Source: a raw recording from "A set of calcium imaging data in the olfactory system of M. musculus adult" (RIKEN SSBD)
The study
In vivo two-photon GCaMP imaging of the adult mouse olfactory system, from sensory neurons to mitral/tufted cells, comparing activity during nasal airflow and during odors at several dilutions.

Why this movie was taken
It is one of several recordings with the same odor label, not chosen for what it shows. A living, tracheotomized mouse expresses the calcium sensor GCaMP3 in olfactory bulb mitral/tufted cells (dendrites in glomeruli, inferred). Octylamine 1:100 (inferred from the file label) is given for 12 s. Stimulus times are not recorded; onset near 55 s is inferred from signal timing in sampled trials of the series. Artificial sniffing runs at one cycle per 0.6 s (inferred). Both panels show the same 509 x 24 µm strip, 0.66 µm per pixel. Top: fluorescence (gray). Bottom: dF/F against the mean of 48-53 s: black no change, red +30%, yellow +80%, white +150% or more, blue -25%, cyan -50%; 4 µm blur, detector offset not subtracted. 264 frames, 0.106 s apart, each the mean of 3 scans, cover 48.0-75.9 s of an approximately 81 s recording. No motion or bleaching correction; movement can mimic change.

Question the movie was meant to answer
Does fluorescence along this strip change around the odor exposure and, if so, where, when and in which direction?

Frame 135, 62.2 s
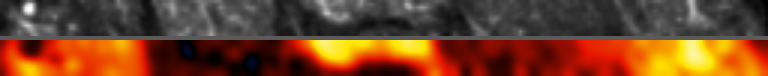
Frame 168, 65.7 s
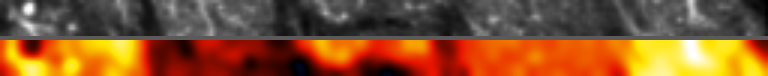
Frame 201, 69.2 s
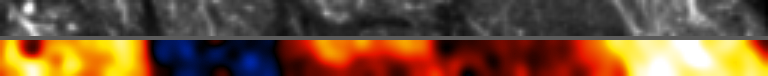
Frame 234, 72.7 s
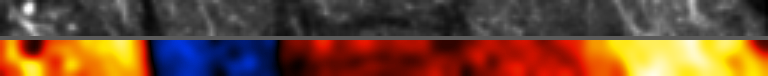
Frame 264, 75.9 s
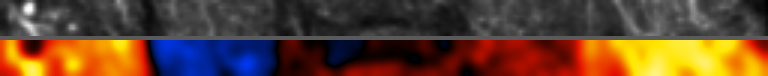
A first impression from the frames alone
After odor-off, neighbouring territories of opposite calcium level both lose sniff locking, so rhythm and mean calcium dissociate. Measured in the notes: after 67 s the first group stays near +70% while its sniff swing falls from about 17% to 3%; the bright territory sits only 5-16% below baseline yet swings 2-3% instead of 9%. The dimmer and second territories still pulse, so the sniff itself has not stopped. A sensor floor cannot easily explain the bright territory here, because it is well above the -30% it reached earlier. Inference: sniff-locked input may be gated separately from tonic drive, for example by presynaptic inhibition or sensory depolarization block, possibly in a spatially restricted zone as the two territories adjoin.

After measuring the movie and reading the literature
Sniff rhythm fades while calcium stays high
In all four repeats from one mouse, when a 12-second odor ended one patch of the olfactory bulb kept its high calcium level but pulsed with each artificial sniff no more than it had in clean air, while the neighbouring patch pulsed at about a quarter of its pre-odor size; the cause was not tested.

Mechanism could not be tested here: there is no airflow trace, no sensory-terminal recording, no control odor and no second animal. What follows is what one strip shows in four repeats.

The bulb is driven by an artificial sniff every 0.6 s. The first reader saw that after odor-off an excited territory and its bright, mildly suppressed neighbour both stop following the sniff despite different calcium levels. Rhythm and mean do part company. In the left group the mean barely changes at odor-off (+57 to +65% afterwards) while the swing falls from 27-30 to 2-3 points; all 40 post-odor cycles counted swing less than any late-odor cycle, and at equal mean the difference is roughly tenfold. In the bright territory all 40 post-odor cycles are smaller than any pre-odor cycle, about a quarter of the original size. Its fall follows odor onset by 12.0-12.1 s in each movie.

Four measurements go against the original wording. The bright territory still follows the sniff, weakly, coherently and with a later phase. The left group mostly returns to its small clean-air swing: 24 of 40 cycles lie within or above its pre-odor range, so a loss of airflow locking there is not shown. The effect is not limited to the two neighbours: dimmer is below every late-odor cycle in 40 of 40 and right in 29 of 40, though both overlap their pre-odor ranges. The second group rebounds (21 of 40 cycles at late-odor level) before decaying.

Processing is an unlikely source. Averaging three scans keeps 95% of this rhythm at all times, and the dark gap shows little of it. Two movies shift by about 1.7 pixels, but the two that barely shift agree. The texture of the bright strip changes somewhat, so a small focus change remains possible. The excerpt ends before recovery; the next movie has full swing again (that file numbers give trial order is assumed).

The simplest account is that odor puffs end while a slow after-response persists. That fits the left group. It does not by itself explain the bright territory, which needs lasting inhibition, desensitization or an unrecorded airflow change; one uniform change in sniff strength fits poorly because territories change by very different factors.

The probable source paper could not be opened. The nearest paper read reports sniff-coupled and tonic glomerular signals, some outlasting the odor; others report persistent post-odor states and airflow-driven rhythm. What remains new is narrow: a switch from strong to clean-air-sized pulsing at constant mean, and a neighbour's reduced clean-air rhythm, in one field of one mouse.

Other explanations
1. Weaker or altered airflow after odor-off (about 18%). For: first, bright and dimmer are below every late-odor cycle in 40 of 40 each, right in 29 of 40; dimmer is at 0.69-0.83 of pre-odor; no flow trace. Against: one gain cannot give 0.23-0.29 in bright and 0.69-0.83 in dimmer, and second stays above pre-odor; rhythm frequency is unchanged. Territories with different flow thresholds could still do it. Test not possible here.
2. Separate gating by presynaptic inhibition or sensory depolarization block in a restricted zone (first reader; about 15%). For: low bright swing while sniffing continues, 4/4. Against: dimmer and right also change, so the zone is not restricted to the pair; no sensory imaging; a block is awkward for a territory below baseline unless others inhibit it.
3. Sensor ceiling, floor or kinetics (about 3%). Against: tenfold matched-mean difference in first; bright sits at -4 to -14%, above its -30 to -33% minimum.
4. Motion, focus or bleaching (about 4%). For: 1.7 px shift in files 12 and 13, texture correlation down to 0.77-0.85, axial motion unmeasured. Against: same result with 0.3 px shift in 14 and 15; pre-odor swing 27.8-29.3% in every file.
5. Mixed phases cancelling in the region mean: rejected for bright; for first, coherence is only 0.23-0.67 but pixelwise swing is itself 7-9 vs 53-60.

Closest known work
Nearest opened: PMC8059884 (passages read; glutamate imaging on mitral/tufted dendrites). Same: sniff-coupled and tonic odor signals differ between glomeruli for one odorant; some have no respiratory coupling; some increases return slowly after offset. Differs: not calcium; in the passages read, no glomerulus goes from coupled to near-uncoupled at odor-off with constant mean. Left as new: that switch, and the lasting reduction of a neighbour's clean-air rhythm.
PMC13066794 (passages read; mouse glomeruli and locust): persistent post-odor states with suppressed and newly active glomeruli; no sniff-cycle amplitude in the passages read.
PMC3027679 (passages read; rat, controlled nasal flow): clean airflow alone drives respiratory-locked mitral/tufted firing and flow rate changes activity; no post-odor change at fixed flow seen.
PMC7378796 (passages read): sniff locking in sensory and bulb neurons, also in GCaMP; no post-odor loss in passages read.
PMC3610170 (passages read): sniff-locked mitral/tufted imaging; warns that odor offset can look like a response if sniffing changes.
PMC4672005 (passages read): adaptation; no match.
PMC3761593 (not open, not read): its title, seen in a check, reports an odor 'afterimage'; possibly the closest for the sustained mean.

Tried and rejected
- One fixed amplitude-versus-mean curve: rejected for first (4/4 matched mean); dimmer agrees (14-17 vs 22-30, 4/4); bright weak (2-7 windows); second mixed (post higher in 1 of 4); right not testable, no matched mean.
- Cycle counts, run on re-check: supported bright; weakened 'first and dimmer fall below their pre-odor swing'; narrowed right to 29 of 40 below late odor, with post/pre mixed (above 1 in 3 of 4).
- Panel or gamma: same fall in dF/F panel; second group clips there early and is not used.
- Fixed-frequency fit: detrended SD agrees for bright (10.1-10.9 to 2.8-3.3) and for first against late odor (26.5-29.1 to 6.6-7.7).
- Scan averaging: keeps 95% of the fundamental and 81% of the second harmonic in all epochs.
- Negative control: dark gap 0.9-2.1 points after odor, about its off-frequency level; positive control: the same fit finds 20-21 points in bright before odor.
- First motion call failed on a software argument; repeated in a check. Axial motion cannot be measured.

